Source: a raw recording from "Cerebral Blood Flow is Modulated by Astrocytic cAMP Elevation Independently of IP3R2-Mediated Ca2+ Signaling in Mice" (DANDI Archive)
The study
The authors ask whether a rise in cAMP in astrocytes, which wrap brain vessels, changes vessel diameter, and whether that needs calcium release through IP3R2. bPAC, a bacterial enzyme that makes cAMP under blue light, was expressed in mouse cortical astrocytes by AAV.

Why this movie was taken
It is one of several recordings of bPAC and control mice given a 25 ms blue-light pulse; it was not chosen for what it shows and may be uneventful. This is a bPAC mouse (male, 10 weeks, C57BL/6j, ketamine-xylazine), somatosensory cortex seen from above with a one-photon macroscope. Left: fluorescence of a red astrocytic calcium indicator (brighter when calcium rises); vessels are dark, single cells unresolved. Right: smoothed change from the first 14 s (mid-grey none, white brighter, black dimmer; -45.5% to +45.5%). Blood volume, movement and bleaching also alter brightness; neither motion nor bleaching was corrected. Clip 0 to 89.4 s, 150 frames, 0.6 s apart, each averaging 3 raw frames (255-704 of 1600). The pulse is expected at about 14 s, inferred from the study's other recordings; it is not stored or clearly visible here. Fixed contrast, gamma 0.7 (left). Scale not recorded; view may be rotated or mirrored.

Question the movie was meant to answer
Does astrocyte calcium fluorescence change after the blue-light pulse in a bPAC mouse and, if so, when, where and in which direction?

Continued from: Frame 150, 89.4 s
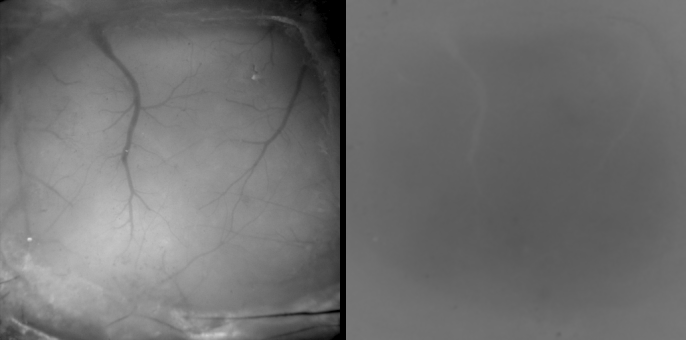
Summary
Astrocytes tile the cortex, contact its vessels with endfeet and store calcium in the endoplasmic reticulum. Here bPAC can raise their cAMP without a receptor, and the indicator reports whether calcium follows. The population stayed at rest until about 15 s, apart from a slight uniform drift that was probably bleaching. From 15.6 s, clearly by 16.2 s, many astrocytes probably raised calcium together, most strongly around the central vessel's terminal branches, with a weaker patch near the upper window edge. The rise deepened in place, reached about 36% at 19.2 s, passed the map's 45.5% limit by 20.4 s and was broadest near 22 s. Clearance then outpaced release, and the signal returned to about baseline by 32 s. It ran on down to about 12 to 13% below baseline in the former core by 40.8 s and stayed there to 89.4 s, while the outer cortex kept slipping slowly. No second release appeared, and the main vessels showed no clear calibre change. Lower calcium, extra blood in small vessels and bleaching could each contribute to this plateau.

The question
Yes, fluorescence changes, in two directions. It rises from 15.6 to 16.2 s, between one and a half and two seconds after the expected pulse, strongest around the central vessel's terminal branches (17.4 to 22.2 s; clear at 19.2 s). It falls through 27.6 s, crosses baseline near 32 s and stays low (40.8 to 89.4 s). The movie answers when, where and in which direction clearly for fluorescence, though the peak size is hidden. It answers only partly for calcium after the pulse: the rise is most simply calcium, the dip is ambiguous, and the pulse time is inferred. Four other recordings were compared closely with it for the trigger: three further bPAC recordings, one from this same mouse, do begin to rise at 15.6 to 16.8 s, and two comparison mice do not, showing only a slow decline of about 3 to 7%. That favours bPAC as the trigger, but cAMP was not measured and IP3R2 is not tested.

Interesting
First, separate areas brightened together, with start times differing by only about 0.2 s across the cortex once scaled for size, suggesting a shared trigger rather than a wave passed between cells. A second recording of the same mouse shows almost the same map, so the place of the response is fixed, probably by expression or light dose. I am confident of the pattern, and fairly so that bPAC is needed. Mapping bPAC expression, moving the light spot and blocking noradrenaline receptors would show whether the route is direct.

Second, small spots outlasted their neighbours at 26.4 to 31.8 s, and the same spots reappear in the second recording of this mouse. Some astrocytes may release calcium longer or clear it more slowly; that the sites recur is fairly sure, but stronger indicator there could contribute because single cells are unresolved. Two-photon imaging with a reference fluorophore would separate these, and IP3R2-deficient mice would show whether that receptor sustains them.

Third, the dip mirrors much of the earlier response, including the upper patch, and outlasts it more than threefold. After about 45 s the core stays level while the outer cortex keeps fading, as if the core were slowly recovering against bleaching. This could mean lasting calcium depression or small-vessel dilation. The overlap is fairly sure, the cause unknown. A calcium-insensitive red fluorophore with reflectance imaging would separate them, and longer recording would reveal recovery.

